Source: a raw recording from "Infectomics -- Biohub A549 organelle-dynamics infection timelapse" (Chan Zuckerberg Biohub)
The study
Live A549 human lung adenocarcinoma cells carrying fluorescent reporters are imaged in 3D over time on Mantis, a combined label-free and light-sheet microscope, with or without virus. With this marker the archive holds 9 uninfected fields (well A2) and 45 dengue virus fields (MOI 5; five other wells).

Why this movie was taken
It is one of the uninfected control fields (no virus or vehicle added), a baseline for the dengue fields; it was not chosen for what it shows and may be uneventful. Left: fluorescence, green = TOMM20 (mitochondria), magenta = pAL40 (viral infection reporter). From general knowledge, not the record, such flavivirus sensors are anchored in the endoplasmic reticulum and move into the nucleus once cut by the viral protease. Right: label-free phase of the same field, one plane. 67 frames, 30 min apart, from 4 h to 37 h after the other wells were infected (taking the archive's 'hours post perturbation' as the first frame); 0.227 µm per pixel. Fluorescence is a projection that may not span the full cell depth, reduced in size, with gamma 0.7 and fixed contrast; the brightest parts can saturate. Bleaching, drift and focus are uncorrected. Fields of one well may overlap.

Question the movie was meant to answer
Without virus, how do the cells, their mitochondria and the reporter's brightness and location look over this period, and does anything change?

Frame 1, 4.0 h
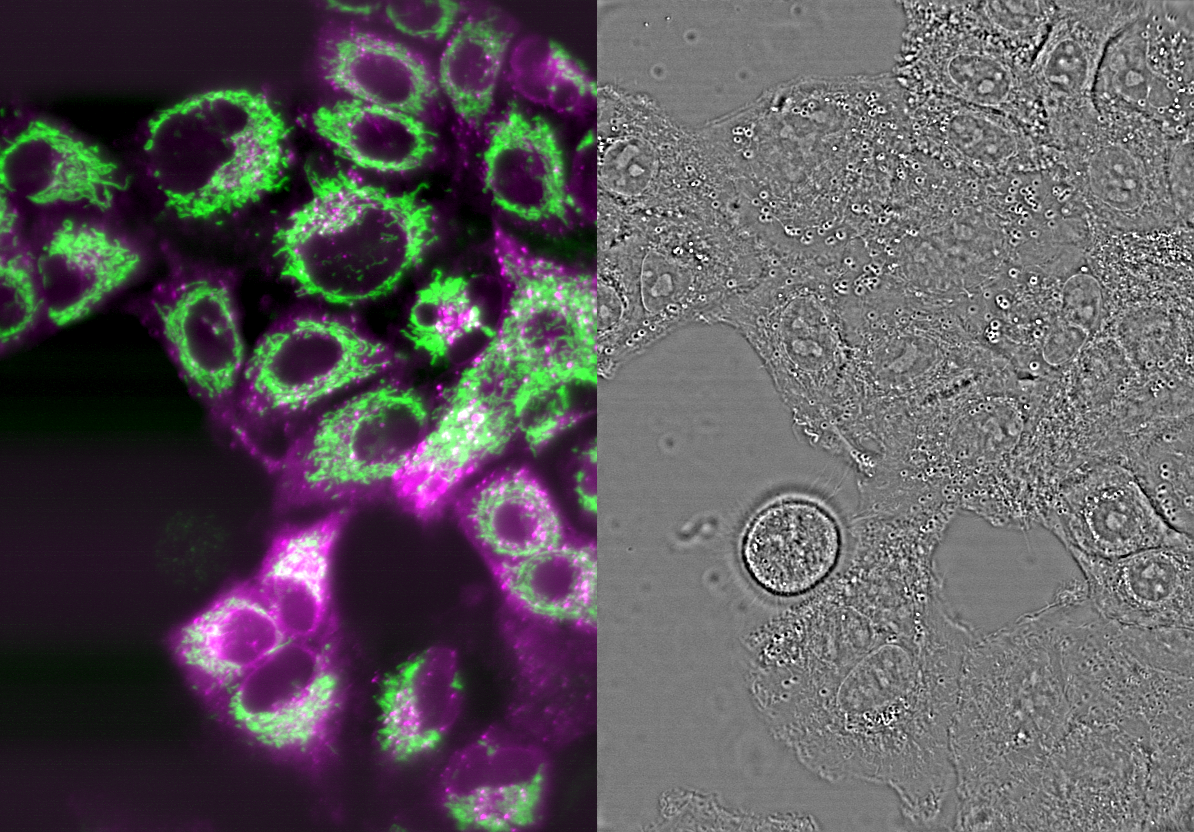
These A549 cells grow as an epithelial sheet with cell-free gaps, and at 4 h they look like spread, metabolically intact interphase cells. Phase shows flat cells with smooth nuclei and distinct nucleoli; the small refractile granules in many cells are probably lipid droplets or other vesicles. TOMM20, a receptor subunit of the outer-membrane import complex, outlines mitochondria, which form dense perinuclear networks of threads with fringes reaching outward. One cell in the sheet instead packs its mitochondria into a thick clump around a reporter-rich centre, possibly a sign of stress or an unusual shape.

The pAL40 sensor should stay on ER membranes until a flavivirus protease frees it to enter the nucleus. With no virus here, the control tests whether location and brightness hold steady without cleavage. Reporter level already differs widely between neighbours, probably through unequal expression. Most of it lies in the cytoplasm, as haze and perinuclear puncta that may be Golgi or lysosomal. Most nuclei are darker than their cytoplasm, but a few strongly expressing cells have nuclear haze, which overlying cytoplasm in the projection could produce.

A rounded cell at the sheet's edge has barely detectable TOMM20. It may be dividing, dying or lying above the imaged depth; one frame cannot decide.

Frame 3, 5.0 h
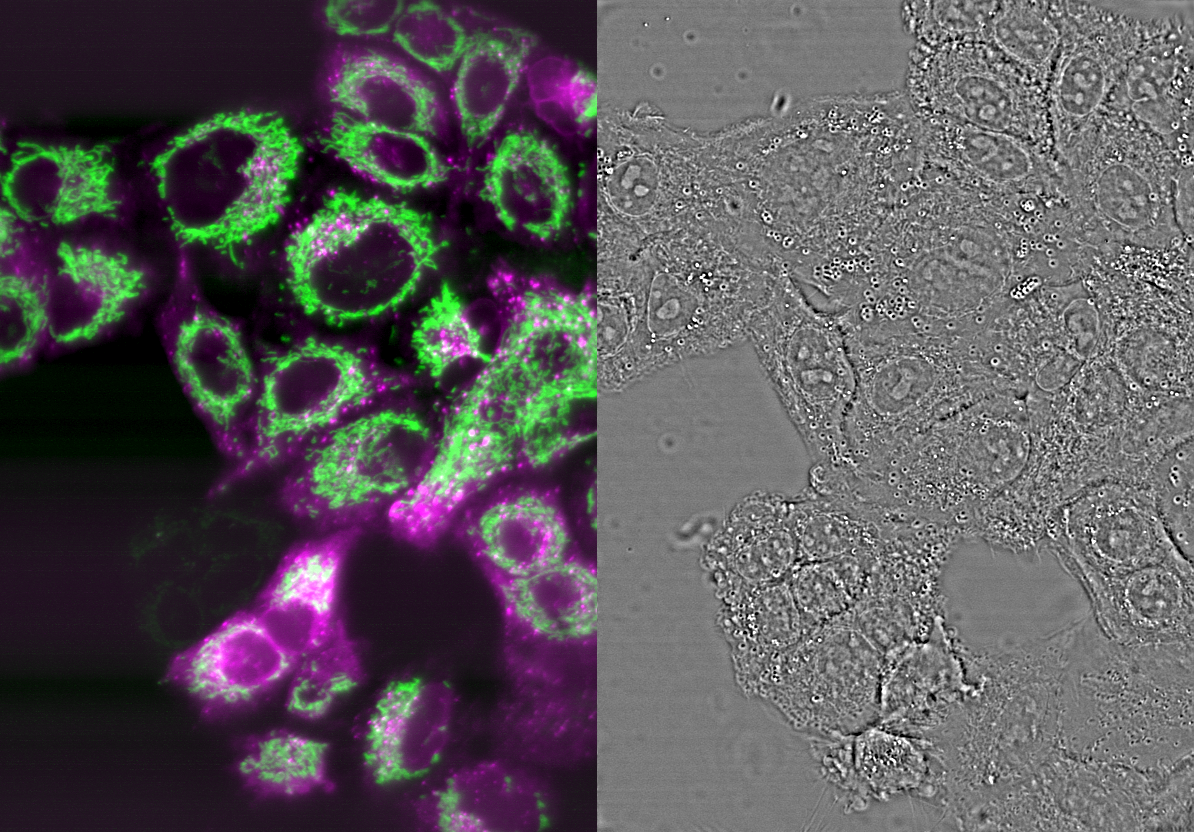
The uninfected sheet is proliferating: two cells divide within this hour. The rounded edge cell was in mitosis, which settles the earlier doubt. It splits into several lobes by 4.5 h, and by 5 h these have flattened back onto the substrate with about four nuclear outlines among them. That suggests a multipolar division, plausible in an aneuploid cancer line, though incomplete cytokinesis could leave some nuclei sharing a cell. Its progeny stay dim for TOMM20 after flattening, so low expression probably explains the weak signal better than depth does.

Below it, a reporter-expressing cell loses its clear nuclear outline and rounds up on retraction fibres, its mitochondria now filling the former nuclear area. By 5 h two compact, ruffled daughters have separated, each inheriting TOMM20-positive mitochondria.

The clumped mitochondria lie beside a paired or lobed nucleus, making unusual organisation likelier than stress. Elsewhere, networks stay threadlike and pAL40 mostly cytoplasmic, with no new nuclear accumulation.

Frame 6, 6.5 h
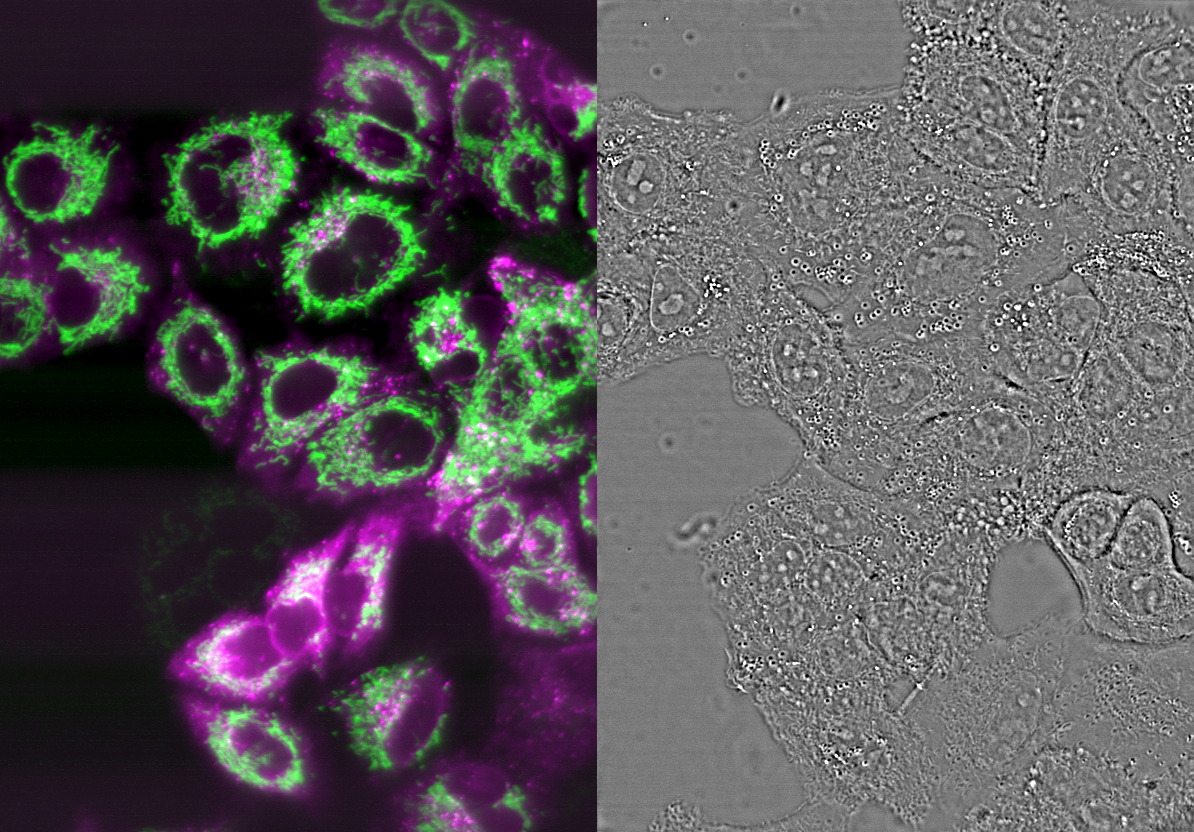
The sheet keeps proliferating: a third cell, on the far side of the enclosed gap, completes mitosis while the earlier daughters return to interphase shape. At 5.0 h it still has a nuclear outline; by 5.5 h it is a sphere with TOMM20-positive mitochondria and reporter puncta dispersed throughout, as expected once the nuclear envelope breaks down. Two round daughters appear by 6.0 h, and by 6.5 h both are respreading, their mitochondria ringing visible nuclei, so organelle order returns within about half an hour.

The daughters of the earlier division have flattened and rebuilt threadlike perinuclear networks. One elongates along the gap and helps narrow it, probably by lamellipodial spreading. The multipolar progeny stay TOMM20-dim though flat, favouring low expression.

In the bright reporter pair, pAL40 traces a thin rim round one nucleus, consistent with ER and nuclear-envelope anchoring. Nuclear haze persists in the strong expressers, including a new daughter, so without virus it is baseline signal, not viral cleavage.

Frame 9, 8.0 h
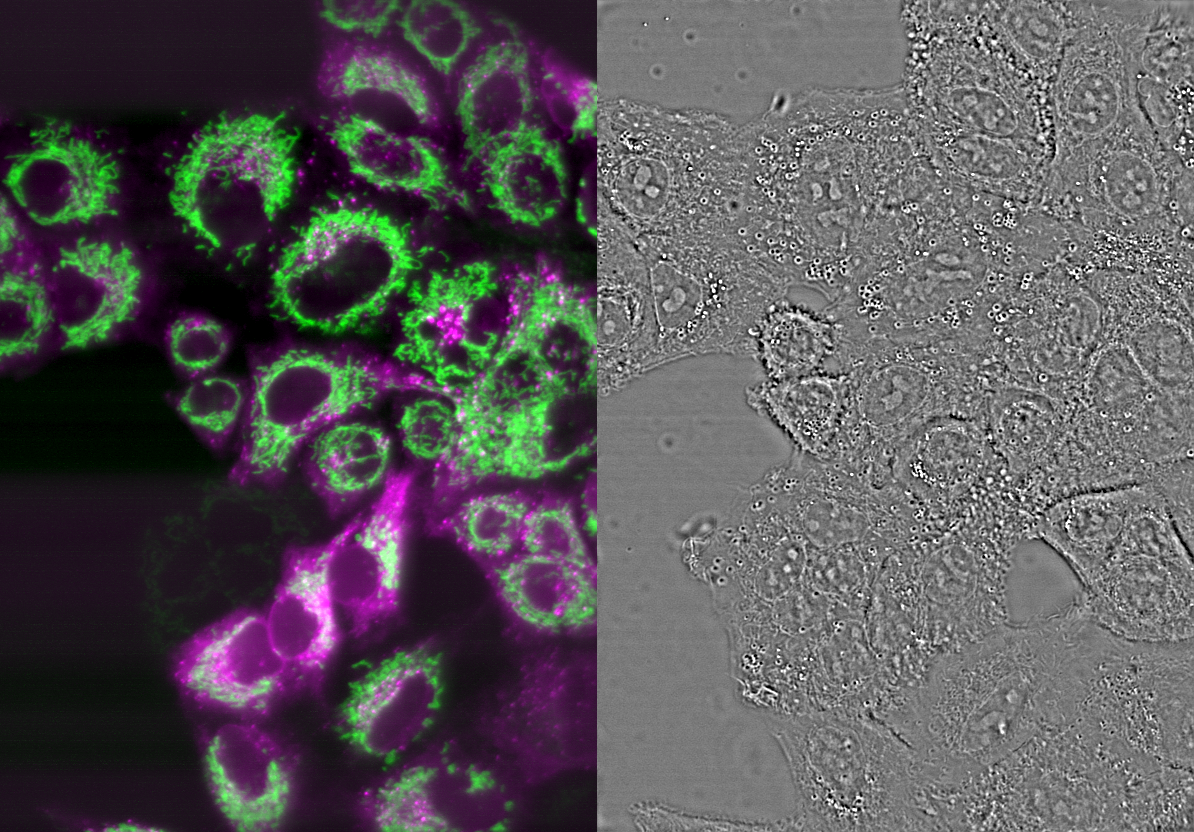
Two more cells divide, the fourth and fifth seen so far, so the uninfected sheet is still cycling briskly. The first, inside the sheet, pulls in its margins by 7.0 h while its mitochondria still skirt a nuclear area. By 7.5 h it is two compact spheres, so it passed from nuclear breakdown to cleavage within about half an hour. The second, at the free edge, is flat at 7.0 h, rounded with mitochondria scattered throughout at 7.5 h, and two cells by 8.0 h. All four daughters again ring their nuclei with mitochondria at 8.0 h, and the interior pair has flattened further than the edge pair, which separated later.

The clumped-mitochondria cell now spreads threads outward around a central cluster of pAL40 puncta beside its nuclear lobes, which argues further against lasting stress; the cluster may be at the centrosome and Golgi.

In the bright expressers, pAL40 still rims the nuclei with the same haze inside, and no cell shows new nuclear accumulation.

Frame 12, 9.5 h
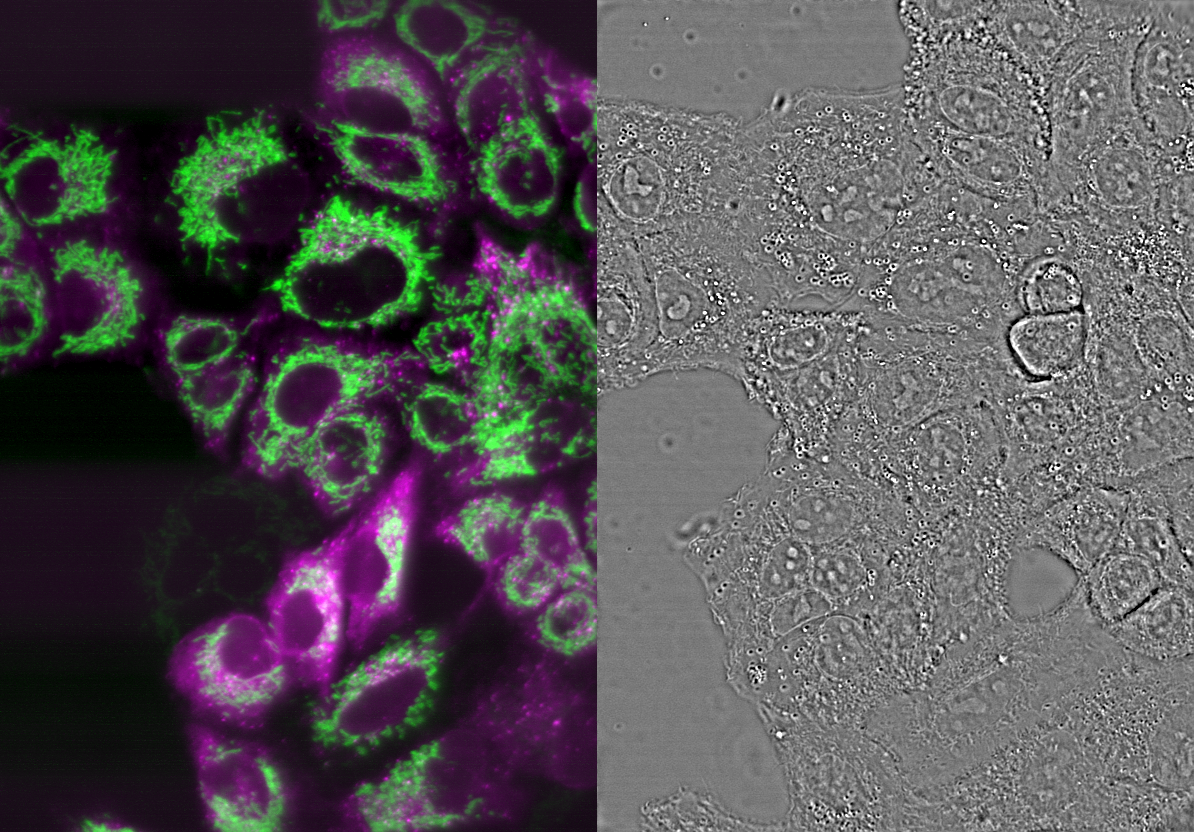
Two more divisions bring the count to seven, and one is the cell with the clumped mitochondria and lobed nucleus. By 8.5 h it rounds up and its mitochondria take over the nuclear areas. At 9.0 h it is a sphere filled with short mitochondrial threads, and by 9.5 h it is two rounded cells. Its ability to divide argues against lasting stress. The daughters look unequal in phase, and most of the bright pAL40 puncta lie with the larger, so vesicle inheritance may be uneven; chromosome segregation cannot be judged here.

Beside the enclosed gap, the larger neighbour of the earlier daughters is spherical at 8.5 h, with mitochondria and reporter puncta dispersed. It has cleaved by 9.0 h, and its daughters ring their nuclei with mitochondria by 9.5 h.

The free-edge daughters flatten and rebuild threadlike networks. One large interphase cell shifts its mitochondria to one side of its nucleus. pAL40 shows no new nuclear accumulation.

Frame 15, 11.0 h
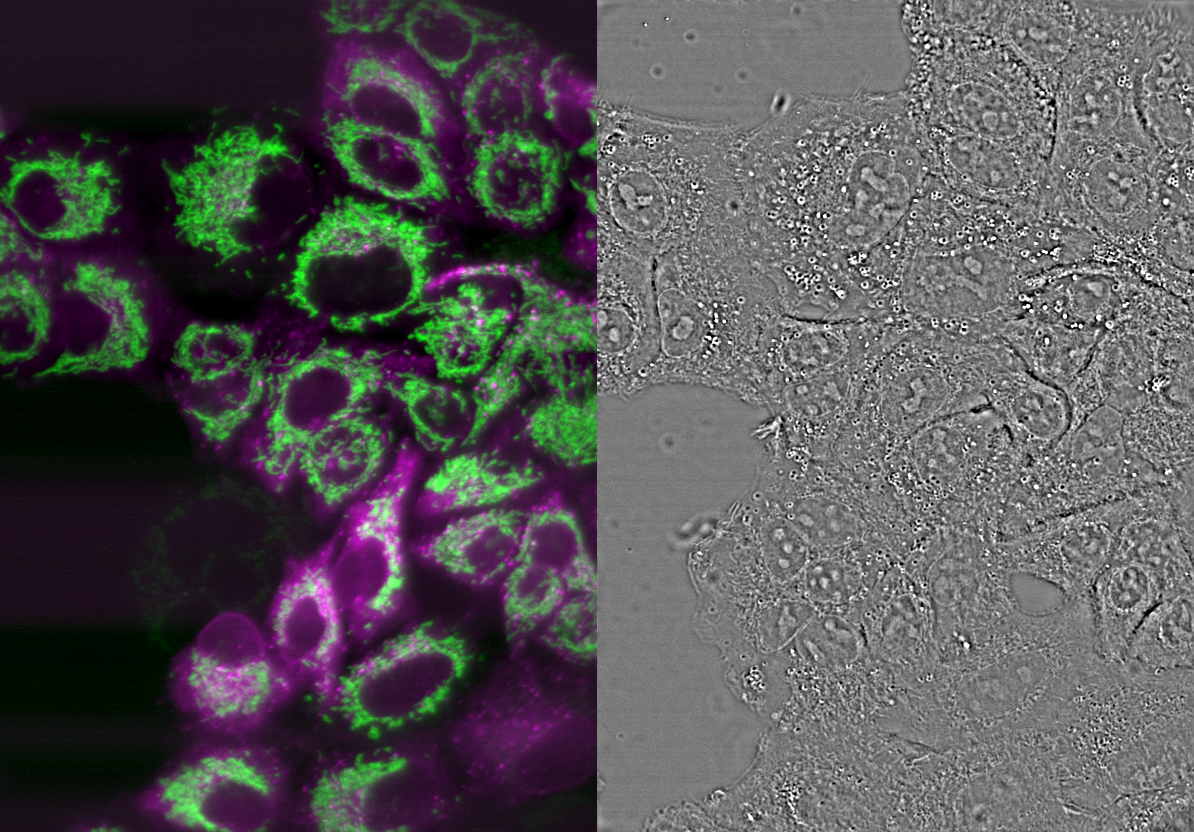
The seventh division's daughters return to interphase form, and no further cell visibly rounds up, so this is a pause after a burst of mitoses, not evidence of arrest. At 10.0 h mitochondria already ring two nuclear areas; by 11.0 h both daughters have flattened, show nucleoli in phase, and carry threadlike networks packed mainly to one side of the upper nucleus. The pAL40 puncta now appear beside both nuclei, which weakens the idea of lopsided vesicle inheritance. A reporter-rich rim curves along the upper daughter and follows a raised phase edge, so it is probably cytoplasm crowded at a cell border.

The enclosed gap shrinks to roughly half its area as the cell above it advances, probably because respreading cells push lamellipodia into free space.

A bright expresser gathers its mitochondria below its nucleus, probably by microtubule transport or nuclear shift. Its nuclear haze was there before, and no other cell gains nuclear reporter.

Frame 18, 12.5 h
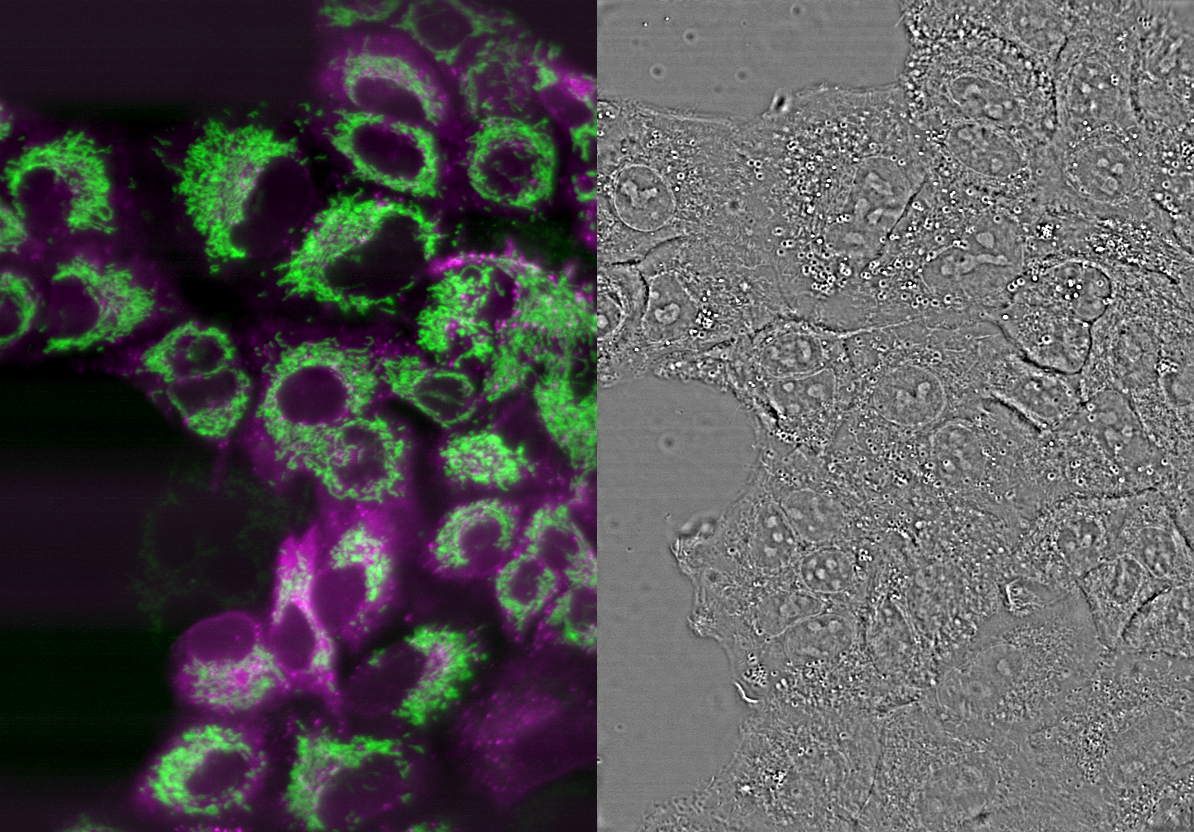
The sheet closes its enclosed gap. The opening narrows by 11.5 h, shrinks further by 12.0 h, and by 12.5 h only a small refractile ruffle marks where the cell margins meet. Closure without any visible nearby division or death suggests that bordering cells crawled over the free substrate, probably by lamellipodia. A thin, smooth lamella from the large cell below now reaches the site, so that cell may have contributed along with the one above.

The same large cell turns a near-complete ring of mitochondria into a crescent on one side of its nucleus, mainly in the last half hour. The threads persist, so this looks like redistribution by microtubule motors or nuclear movement rather than fragmentation. Nearby, the bright daughter that had elongated along the gap after the second division loses its pointed extension and spreads into a broad, reporter-filled lamella.

No cell clearly enters mitosis, so the pause continues. Nuclear pAL40 haze stays confined to the strong expressers that already had it, so reporter location remains at baseline.

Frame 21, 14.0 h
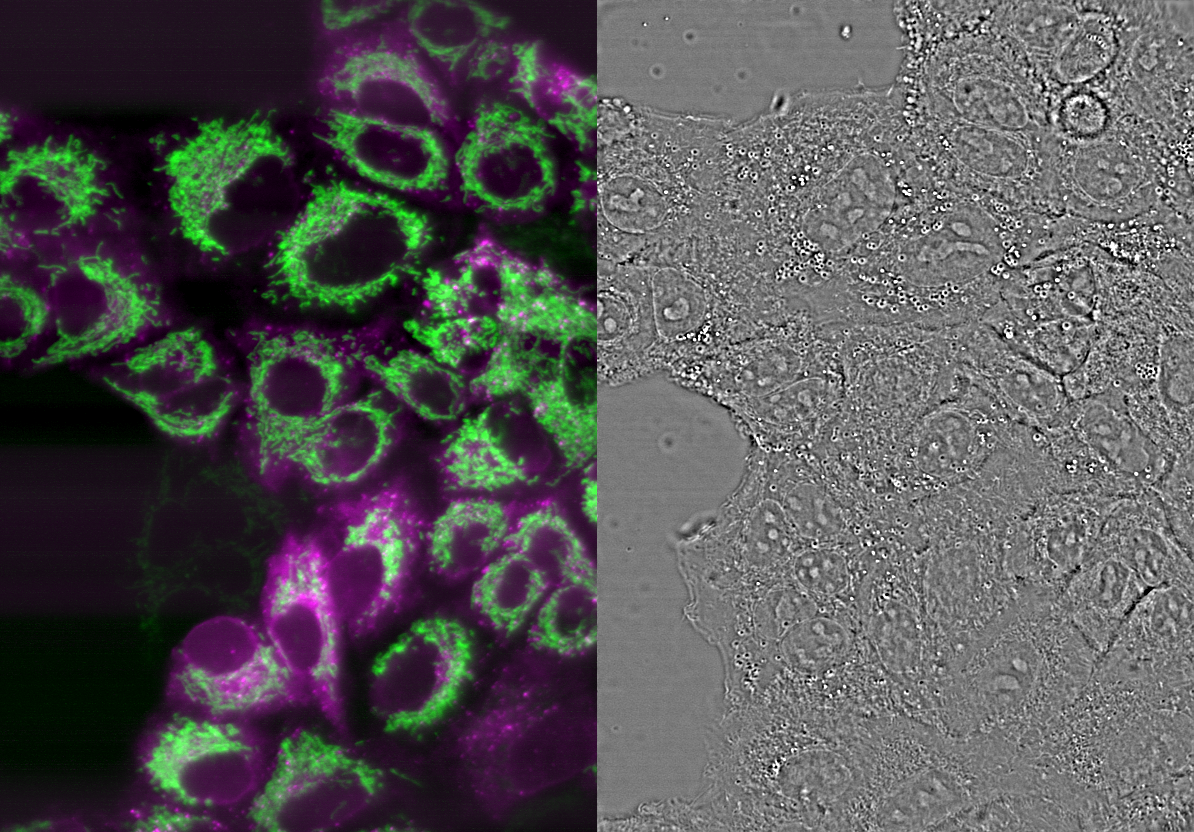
The newly closed sheet settles into a flatter, continuous layer. The ruffle at the seam is gone by 13.0 h and does not reopen, so the margins probably formed lasting contacts. The raised edge between the recent daughters flattens by 14.0 h as its pAL40-rich rim breaks into scattered puncta, supporting cytoplasm crowded at a border.

Mitochondria keep repositioning without losing their threads. In a large cell above the centre, they extend from one side into a near-complete ring. The cell below the seam re-wraps its nucleus as that nucleus moves toward its mitochondrial crescent, so the earlier asymmetry was reversible and nuclear movement likely contributes.

Near the upper edge, a cell develops a raised, curved margin by 13.5 h, and at 14.0 h a small refractile sphere lies beside an oval cell. The sphere has little TOMM20 signal, so division, extrusion or death all remain possible.

pAL40 haze remains in the same strong expressers' nuclei, with no clear new accumulation.

